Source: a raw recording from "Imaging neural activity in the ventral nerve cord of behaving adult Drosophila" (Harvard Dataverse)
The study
The authors open the dorsal thorax of adult flies to image neurons of the nerve cord and neck connective by two-photon microscopy while the tethered fly moves on an air-supported ball.

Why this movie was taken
It is one whole trial of many, collected to assess the functional properties of Moonwalker Descending Neurons (MDNs), brain-to-nerve-cord cells whose natural activity was unknown. Whether this trial entered the published analysis is not stated. Adult female, MDN-1-Gal4 driving GCaMP6s (cyan, calcium) and tdTomato (red, activity-independent); white is both. Left: x-z cross-section of the neck connective cutting axons; spots are not individually identified, may include other axons, and the fly's left/right is unrecorded. 0.145 µm/px horizontally; vertical is depth, scale unknown, and optics elongate spots. Each frame averages 2 scans, smoothed, without added motion correction; shifts or changes shared by both colours suggest tissue motion. Right: simultaneous infrared side view, one snapshot per frame; yellow is a computed tint for pixels that moved, so steps and walking direction are not resolved. It is black where video is missing (video covers 1.0-289.5 s). 300 frames, 0.968 s apart, 0-289.5 s. Behaviour is spontaneous apart from air puffs at 221.1 and 233.7 s. No control group.

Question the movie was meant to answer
Does calcium in these axons change over the trial, and how do any changes relate in time to the fly's movements and the air puffs?

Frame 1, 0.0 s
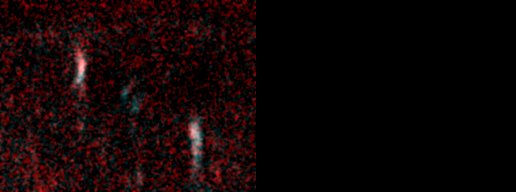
Moonwalker Descending Neurons carry commands from the brain through the neck connective to the leg circuits of the ventral nerve cord. Other work describes two such cells per brain hemisphere, and forcing them to fire makes a fly walk backward. The open question is when they fire on their own. Spikes open voltage-gated calcium channels, and GCaMP6s in the axon brightens as calcium enters, then dims over a second or more as calcium is cleared. The signal therefore reports bursts of firing rather than single spikes. tdTomato fills the same axons and ignores calcium, so a rise in GCaMP6s alone suggests activity, whereas both changing together suggests the neck tissue moved.

At the start, two well-labelled axon profiles, one on each side of the connective, carry both proteins. In one, tdTomato is strong relative to GCaMP6s; in the other the two are closer to balanced. Two fainter profiles between them show mostly GCaMP6s and may be other axons. These differences could reflect expression or depth as easily as calcium, so this frame sets a baseline but cannot show whether the axons are silent or firing. The fly's behaviour is still unknown because its video has not begun.

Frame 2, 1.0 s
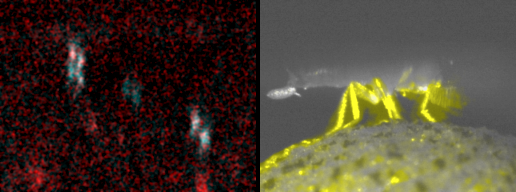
The fly is active as its video begins: the movement tint covers legs along the whole body and the edge and patches of the ball, so the legs are probably pushing against it. Walking and grooming or struggling cannot be separated here, nor forward from backward walking, the distinction that matters most for MDNs.

Calcium may be entering both outer axons at once. In each, GCaMP6s gains on tdTomato within a second, bringing the two to about balance. In the first axon GCaMP6s nearly doubles while total tdTomato does not fall; in the second GCaMP6s rises slightly and tdTomato drops, so the gain there is less certain. Both outer profiles have also shifted and broken into staggered or doubled pieces, and the two central ones have blurred into one, so the neck tissue probably moved during or between the two averaged scans, perhaps pulled by the fly's own effort. A simple shift should affect both proteins alike, which favours a real rise, but a single step is weak evidence. A rise lasting several frames, without a matching tdTomato change, would favour firing.

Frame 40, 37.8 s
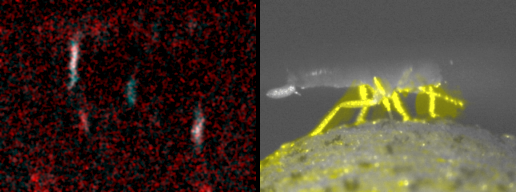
Both outer axons probably fire strongly early in this interval, fall quiet, then partly recover. GCaMP6s climbs together in both from 1.0 s to a peak at 3.9 s, among the strongest shared signals a burst could give here, dips near 6 s, and stays raised to about 12-13 s. It then fades, so that tdTomato dominates both by 18.4 s and through 25.2 s. From 29 to 35 s GCaMP6s is clearly high again in the first axon but only near balance in the second, so this return is one-sided; by now it is modest in both. The central profile kept its GCaMP6s through the dip, so a general loss of detection is unlikely. Slower firing followed by renewed firing fits best, though the profiles keep shifting and splitting.

The legs move at every moment, so movement alone does not set this signal. At the 3.9 s peak the ball is turning less and a limb at one end of the body sweeps off it. The ball shows little motion at 19.4 s but is probably rotating fast at 25.2 s, while axonal GCaMP6s is low both times. If these are MDNs, their calcium may follow a particular kind of movement, but walking direction remains unresolved.

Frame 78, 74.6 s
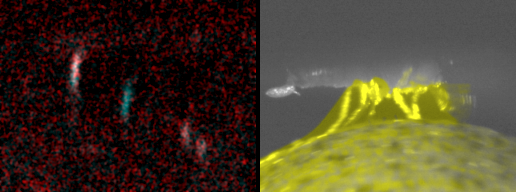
The two outer axons probably fired together in a burst. GCaMP6s was low in both at 43.6 s, rose from 48.4 s to a shared peak at 49.4 s, was still high at 51.3 s and largely gone by 53.2 s, with a smaller shared rise at 68.7 s and another fall by 74.6 s. tdTomato is also strong at 50.3 s, when the profiles are less broken up, so better alignment of the tissue adds something. Still, the balance shifts toward GCaMP6s in both axons, which suggests calcium entry. The rise on both sides of the connective suggests shared drive from the brain, as a paired descending command would receive. The central profile shows no comparable rise, so it probably belongs to a separate axon.

The ball turns throughout the burst. At 62.9-63.9 s the fly instead stops driving the ball: most legs stand still while legs at one end sweep off it, probably in grooming, and GCaMP6s stays below tdTomato in both axons. Now the ball is strongly blurred, and the outer axons' GCaMP6s is again low, as at 25.2 s. Neither vigorous movement nor grooming alone therefore raises their calcium. Forward walking would suit quiet MDNs, but direction is unresolved.

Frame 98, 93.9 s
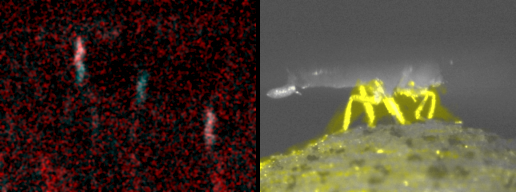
The two outer axons probably go through two brief, shared rises in calcium, each gone within several seconds. GCaMP6s gains on tdTomato in both at 77.5 s and peaks at 78.4 s, fades so that tdTomato dominates at 83.2 s, returns in both at 87.1 s, remains high mainly in the first axon at 88.1 s, and is low again by 91.0 s. The profiles split and shift at several of these moments, so motion contributes. Yet the central profile does not brighten during either rise, so better detection across the whole connective is an unlikely cause. The repeated pairing supports a common drive to both sides.

The rises do not follow ball speed. The first starts while the ball turns fast and peaks as it slows; the second reaches its height in the first axon at 88.1 s, when the ball moves as strongly as at any time so far. At 74.6 and 91.0 s, similarly strong ball motion goes with low GCaMP6s. A change of direction or of step type could accompany the firing, but this is a guess. Now the ball is sharper and the legs stand more upright, probably in slow stepping, while tdTomato still dominates in both outer axons. Slow movement alone is therefore not enough.

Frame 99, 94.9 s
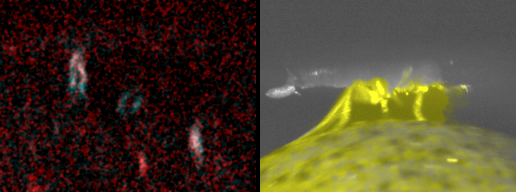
The fly's leg motor circuits switch within a second from a pause or slow stepping to vigorous movement. The legs, distinct a moment ago, now smear into sweeping arcs, and the ball's pattern blurs as they probably drive it round. Whether this is forward walking, backward walking or a struggle remains unresolved.

The effort probably pulls on the neck. All three main axon profiles shift the same way in depth, and the central one and the second outer one also move sideways together by about 1.5-2 µm, while the first outer axon hardly moves sideways. The first outer axon looks doubled and the central profile opens into fragments, as expected if the tissue moved between the averaged scans. GCaMP6s gains slightly on tdTomato in both outer axons, but this is too small and too tangled with the shift to show a burst. Strong movement thus begins without a clear calcium rise, though GCaMP6s is slow enough that firing at the onset might only show in the next frames. The small tdTomato-only spot near the second axon may be tissue brought into the plane, or noise.

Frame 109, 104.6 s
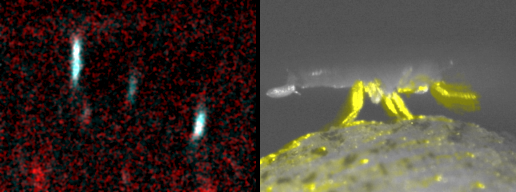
The two outer axons build a shared calcium rise over about 3-4 s, the clearest gradual build-up so far. tdTomato still leads in both at 99.7 s. GCaMP6s passes it in both at 100.7 s, keeps growing to a peak at 103.6 s, and is still strong though already declining now. Tissue motion is a poor explanation: both profiles were already compact at 99.7 s, with tdTomato strong but GCaMP6s low, and the central profile changes little. The sustained growth suggests repeated firing under a common drive.

The rise begins about 6 s after the vigorous movement at 94.9 s, too late to be just GCaMP6s lag from that onset. It starts while the ball is again turning fast, and the ball keeps turning through the peak, so it does not wait for slowing. Only now does the ball nearly stop, the swept leg area shrink and a limb at one end of the body extend off the ball, after the calcium peak. The firing may therefore accompany a particular kind of stepping, perhaps including backward steps, or lead up to this change of posture, but direction is unresolved and the order does not show cause.

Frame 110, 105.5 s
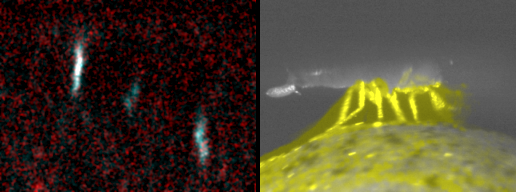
The fly resumes vigorous leg movement within a second after a momentary pause, while calcium in both outer axons is still high. The swept area now fills the space beneath the body, with several legs reaching the ball. The ball's speckles stretch into streaks roughly along the fly's long axis, as expected if the legs are driving it in walking, though forward and backward give the same streaks.

Calcium began to rise about 5 s ago, during earlier ball motion that paused only at 104.6 s, so the signal cannot be read as preparation for this particular bout. At 74.6 and 91.0 s, strong ball motion went with low GCaMP6s. The present overlap shows that high calcium is not confined to slower moments, though slow GCaMP6s decay could carry over from earlier firing.

All three profiles shift the same way in depth, so the effort probably pulls on the neck. The second axon stretches and dims in both proteins, which suggests motion rather than calcium clearance; its GCaMP6s still outweighs tdTomato.

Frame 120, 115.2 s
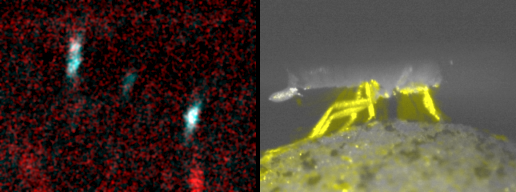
Firing in the two outer axons probably subsides and then resumes together. By 107.5 s GCaMP6s has fallen toward or below tdTomato in both, and tdTomato dominates through 113.3 s, consistent with calcium being cleared once spiking slows. GCaMP6s starts to return at 114.2 s and is strong again in both at 115.2 s, roughly a threefold gain on tdTomato within 2 s. Tissue motion splits all three profiles sideways at 108.4 s, but it does not explain the rise: the central profile keeps its GCaMP6s through the dip and is fainter now. The tdTomato-only patch below the second axon gains no GCaMP6s either; its recurrence makes noise, suggested at 94.9 s, less likely.

The ball turns through the low spell and is still turning at 114.2 s, when the rise begins; only now is it slower, with the legs newly arranged and none sweeping beyond the body at the end where limbs often extend. The change of leg movement and the firing therefore come close together, but slowing does not precede the rise. The ball was also sharp at 107.5 s as calcium fell, so slowing alone is insufficient. Backward steps remain possible but unresolved.

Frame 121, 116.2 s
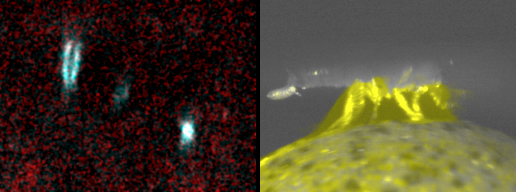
The fly resumes vigorous movement while calcium in both outer axons is near its highest. The legs now sweep the whole space beneath the body and the ball's speckles streak. GCaMP6s was already strong in both axons a second ago, but the ball had also been turning at 113-114 s and only slowed briefly, so this order, like that at 104.6-105.5 s, does not show that firing prepares the bout. Strong bouts have also come without high calcium, so it is not a general walking signal, and backward steps remain unresolved.

All three profiles shift the same way in depth, probably because the effort pulls on the neck, and the tdTomato-only patch near the second axon leaves view, perhaps carried with the tissue. The first axon appears as two parallel strands, both rich in GCaMP6s. These may be one axon caught at two positions, since profiles have doubled with motion before, or two neighbouring MDN axons, since the second outer profile stays single.

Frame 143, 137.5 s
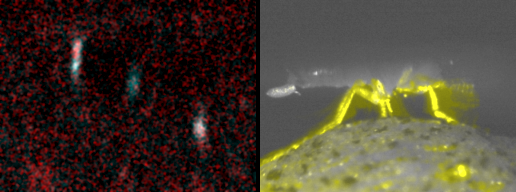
Both outer axons probably complete another shared firing cycle. Their GCaMP6s declines from 116 s to near balance with tdTomato at 120-125 s, and tdTomato dominates by 126.8-127.8 s. It then rises within about 2 s, holds a high plateau in both from 129.7 to 133.6 s, and has fallen by 137.5 s, as expected when spiking slows and calcium is cleared. A plateau of about 4 s, longer than a single burst should leave behind, suggests continued firing.

The fly is in slow movement or a pause at 123.0 s with intermediate calcium, and moving vigorously at 126.8 s with low calcium. The rise then appears while the ball is still turning and the plateau continues as it speeds up; calcium is lower now that the ball is sharper. The axons may therefore serve a particular kind of bout rather than slowing; backward walking is possible but unresolved.

The profiles shift sideways together early in the plateau, but GCaMP6s stays high in both while they return and change shape, so a plane shift cannot explain it. The first axon's paired strands at 133.6 s merge at calmer moments, which favours motion doubling over two separate axons.

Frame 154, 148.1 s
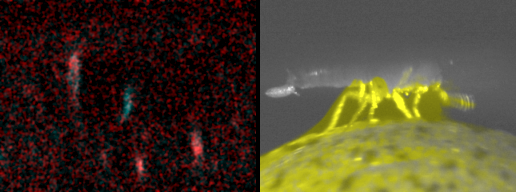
Both outer axons probably stay quiet through a sustained bout of leg movement. The decline was incomplete at 137.5 s, when GCaMP6s still matched tdTomato in the second axon and part of the first. It has fallen further in both by 139.4 s, and tdTomato dominates or at least matches it through 148.1 s. Slight, brief gains, as at 146.2 s, are no larger than the flicker. The central profile keeps its GCaMP6s, so a general loss of detection is unlikely, although the second axon dims in both proteins at 141.4 s, as tissue motion would cause.

The legs change configuration repeatedly, suggesting stepping, and the ball blurs at most sampled moments but sharpens at 146.2 s without a clear calcium rise. Neither vigorous movement nor a brief slowing is therefore enough to drive these axons. Quiet MDNs would suit forward walking, but direction remains unresolved.

A compact tdTomato-only spot now lies deep to the central profile, with fainter signal nearby earlier. It is probably another structure brought into the plane, and gives no sign of activity.

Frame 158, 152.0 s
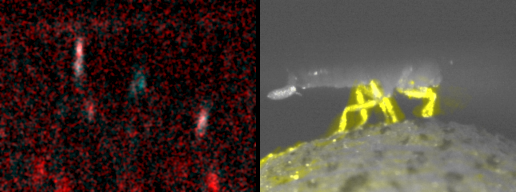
The two outer axons probably stay quiet as the fly slows almost to a stop. tdTomato dominates at 149.1 and 150.0 s; GCaMP6s gains a little in both at 151.0 s but remains below tdTomato, and it is already slipping at 152.0 s. The gain is shared but no larger than a flicker at 145.2 s, and far below the rises at 103.6 and 115.2 s, so it does not show a burst. The second axon was faint and bent at 149.1 s, so better alignment could account for part of it.

The ball blurs strongly at 148.1 s, slows from 150.0 s and is nearly still now, while the swept leg area shrinks and a leg at one end of the body is held bent off the ball. This resembles 104.6 s in posture but comes without the calcium, so slowing and this posture are not enough to drive the axons.

All three main profiles now lie shallower and slightly sideways, so the neck probably shifts as the fly's posture changes. The tdTomato-only patches change position and gain no GCaMP6s, as expected of other tissue entering the plane.

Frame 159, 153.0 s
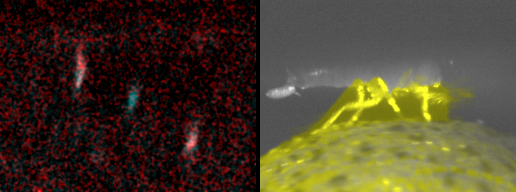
The fly's leg motor circuits launch a vigorous bout within a second, so the near-stillness at 152.0 s was only a brief pause rather than a lasting change of posture. The legs now sweep most of the space beneath the body, one stretches far out along the ball, and the ball's surface blurs as they probably drive it round.

Calcium in the two outer axons does not rise with this effort. tdTomato clearly leads GCaMP6s in both, as it did during the pause, so this bout starts without raised calcium beforehand, unlike the resumptions at 105.5 and 116.2 s. Firing is therefore not needed to launch vigorous leg movement. Firing at the onset could still appear in the next frames.

All three profiles shift deeper, and the second axon also moves sideways, toward the first, by about 1.5 µm, so the effort probably pulls unevenly on the neck. The deep tdTomato-only patches leave view, probably carried along with the tissue.

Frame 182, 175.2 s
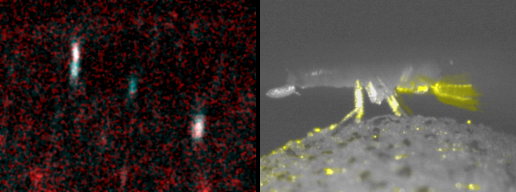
The two outer axons probably stay quiet for about 16 s of mostly vigorous leg movement, then give two modest shared rises. tdTomato dominates in both through 169.4 s, so the bout at 153.0 s was not followed by a clear rise; with the low spell before it, the axons have been quiet for about 30 s. GCaMP6s reaches or slightly exceeds tdTomato in both at 170.4-171.4 s, slips back by 173.3 s, and returns to about balance at 174.3 s and now. Steadier tissue probably sharpens the present signal, since tdTomato is bright too, but the central profile is small and dim, which argues against better detection everywhere.

The first rise comes while the ball blurs strongly, so it does not wait for slowing. The second comes as the ball slows to a stop and the remaining visible legs stand nearly still, while legs at one end of the body sweep off the ball, probably rubbing together in grooming. Renewed firing may therefore accompany the switch to this behaviour, though both rises are small beside those at 103.6 and 130.7 s. Whether the bout included backward steps is unresolved.

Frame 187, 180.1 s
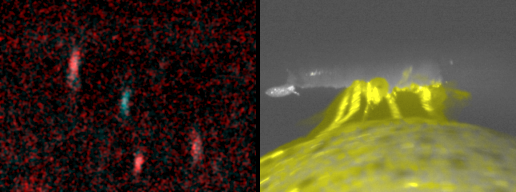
The two outer axons probably stop firing together while the fly is still off the ball's drive, and calcium is cleared over about 3 s. GCaMP6s is already slipping at 176.2 s, is modest in both at 177.2 s, low by 178.1 s, and tdTomato dominates now. The central profile keeps its GCaMP6s, so lost detection is unlikely, although the second axon also dims in tdTomato as it smears and shifts.

The fall begins while the ball is still and the legs at one end keep sweeping in probable grooming, so grooming alone does not sustain this firing. The raised signal at 175.2 s was therefore more likely the tail of activity during the previous bout or the switch. Supporting legs stir at 178.2 s, and by 180.1 s the ball blurs strongly. This bout starts once calcium is already low, as at 153.0 s, so firing of these axons is not needed to launch it.

All three profiles move deeper as the effort probably pulls on the neck, bringing a tdTomato-only structure into the plane.

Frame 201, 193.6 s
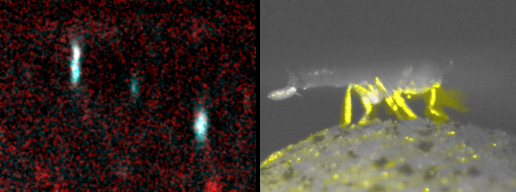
The two outer axons probably fire together in two closely spaced bursts, ending the quiet spell at 180.1 s. tdTomato still leads at 182.0 and 184.9 s; GCaMP6s then rises in both by 186.9 s, is strong at 188.8 s, falls by 191.7 s, most clearly in the second axon, and is strong again now. The second axon is bent or doubled during the first rise, so motion contributes, and compact, well-aligned profiles probably sharpen the present peak. But the central profile is dim or fragmented at both peaks, which argues against better detection everywhere.

The vigorous ball motion of 180.1 s gives way to slower turning, with the legs changing configuration as in stepping. Low calcium at 182.0 and 184.9 s shows again that slowing alone is insufficient. GCaMP6s drops when leg sweep and ball blur increase at 191.7 s, then returns as the ball nearly stops, suggesting a link to hesitant stepping or direction changes. Backward steps remain unresolved. All three profiles now lie shallower and the tdTomato-only structure has left view, as expected if the neck relaxes.

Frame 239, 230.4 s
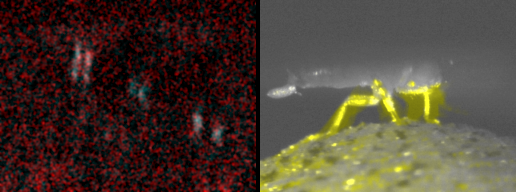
The two outer axons probably keep firing together for several more seconds, fall silent during grooming, then fire again with the first air puff (221.1 s). GCaMP6s stays very high in both to 198.4 s, even as the ball stops and legs at one end begin a probable grooming sweep. It then halves in about 2 s and tdTomato dominates by 203 s, while grooming continues, as expected when spiking stops and calcium is cleared. GCaMP6s remains low to 220.7 s, through grooming and stepping, apart from a small gain at 212-213 s, clearer in the second axon.

The next rise starts within about a second of the puff: GCaMP6s is low in both at 220.7 s, near balance at 221.7 s and strong at 222.6 s, a roughly fourfold gain on tdTomato in 2 s. The fly also leaves off sweeping its legs and starts stepping on a turning ball. The central profile does not brighten, which argues against better detection everywhere. The puff may have recruited a shared command, perhaps for backward steps, or made the fly move, with firing tied to that movement; similar rises also came without puffs.

The signal decays over about 8 s to below balance now, before the second puff. All three profiles are doubled, which favours tissue motion over paired axons.

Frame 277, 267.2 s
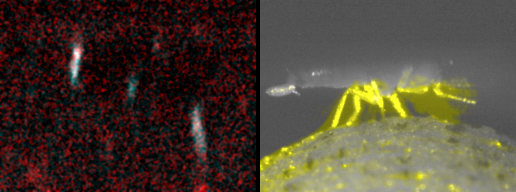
The two outer axons probably respond little to the second air puff (233.7 s), then fire together twice without one. GCaMP6s makes only a small, brief gain to balance at 234.3 s, within the range of ordinary fluctuation, and tdTomato leads from 236.2 through 248.8 s. The first puff was followed by a strong rise, so these axons' response to puffs is not consistent. At that puff the fly had been sweeping its legs on a slowly turning ball; at this one it was already stepping, so its state could matter, but two puffs cannot test this.

A first shared rise appears at 249.7-251.7 s and fades by 254.6 s. A second, stronger one starts at 259.4 s and peaks at 261.4 s. Compact profiles sharpen it, but the central profile does not brighten, so calcium entry fits best. GCaMP6s then falls by 264.3 s to about balance with tdTomato and stays there rather than clearing, which suggests some continued firing.

The legs step vigorously and the ball turns fast at 246.8, 253.6 and 255.6 s while calcium is low or falling; both rises come with moderate ball motion. The ball nearly stopped at 241.0 s without a rise, so slowing alone remains insufficient, and backward steps unresolved.

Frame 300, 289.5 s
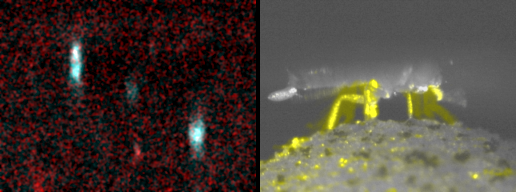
The two outer axons probably go on firing moderately, stop while the fly grooms, then fire together in a strong burst at the end. GCaMP6s stays near balance with tdTomato to 272 s, more so in the first axon, and then rises above it in both at 273-278 s, at times more in one axon than the other. It falls within about 3 s once the fly settles on a still ball with legs sweeping off one end, in probable grooming, much as it fell in the grooming spells near 176 and 199 s. tdTomato dominates both from 281 to 286.5 s, including a vigorous bout at 285.6-286.5 s. GCaMP6s returns in both from 287.5 s and clearly outweighs tdTomato by 289.5 s. The central profile is fainter than before, which argues against better detection everywhere, although compact profiles sharpen the peak.

The final rise begins as the ball slows after that bout and the legs take a new arrangement, so it fits a switch of movement. Across the trial, these axons' calcium rises jointly and repeatedly, and falls during settled grooming, but does not follow movement strength, slowing or puffs reliably. Whether its rises include backward steps, as MDN function would predict, stays unresolved.

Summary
Moonwalker Descending Neurons carry brain commands to the leg circuits of the nerve cord. When they fire, calcium enters their axons and GCaMP6s brightens relative to tdTomato; as firing slows, calcium is cleared over seconds. The two outer axons, probably MDNs, rise and fall together throughout (correlation of their GCaMP6s/tdTomato ratios about 0.9). Clear shared rises span 2-13 s, peak at 49.4, 78.4, 103.6 and 116.2 s, hold at 129.7-133.6 s, dominate 187-198 s with a dip at 192.6 s, and recur at 222.6, 250.7, 261.4, 273-278 and 289.5 s; that at 171-175 s is modest. Between them the axons are probably quieter, notably for about 30 s from 139 s, and at 203-220.7, 237-248 and 281-286.5 s.

The fly alternates between vigorous leg bouts, slower stepping, pauses and probable grooming. Bouts often displace the connective, splitting or shifting all profiles. GCaMP6s in the outer axons varies four- to fivefold between low and high spells while the central profile stays flat, which supports real calcium entry. tdTomato in the outer axons also rises by roughly 30-40%, so a plane shift or signal leaking between channels adds something.

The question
The movie answers this partly. Calcium probably does change, by far more than tdTomato. It does not follow movement strength: the ratio has no reliable correlation with ball or leg motion, rises begin on a turning ball (100.7, 114.2 s) as well as a slowing one (287.5 s), and vigorous bouts come with low calcium (74.6, 153.0, 180.1 s). In settled grooming calcium falls within a few seconds (176, 199, 279 s). Calcium rose about fourfold within 2 s of the first puff, having been low until then, but barely after the second; puffs in another fly of this dataset gave no rise. Two puffs cannot separate a puff response from the movement it provoked. Walking direction is unresolved, so a link to backward walking is untested.

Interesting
1. The outer axons rise together. This could mean common brain input or coupling between the two sides: a preprint reports that gap junctions let the four MDNs fire synchronously, which they need to start backward walking (PMC13001486). Confidence in the pairing is high, because frame-to-frame ratio changes are shared (correlation about 0.66) while tdTomato changes are not, and the pairing recurs in two other flies. Removing the gap junctions in MDNs while imaging both axons would separate coupling from common input.

2. Rises come when the legs sweep less beyond the end of the body where limbs groom or reach. The association is weak (correlation about -0.24) but exceeded shuffled controls; ball motion shows none here, though other flies are quieter when the ball moves. The axons may signal a particular kind of step or transition rather than effort. Confidence is low. Leg tracking aligned to signed walking velocity could test it, and brief activation or silencing could test cause.

3. The central, GCaMP6s-rich profile stays flat whether the outer axons are high or low, so opposing activity is not supported. It is probably another cell type, perhaps one that is steadily active or simply unresponsive here. Its independence is moderately sure; its identity is unknown. Single-cell labelling and volumetric imaging could settle it.

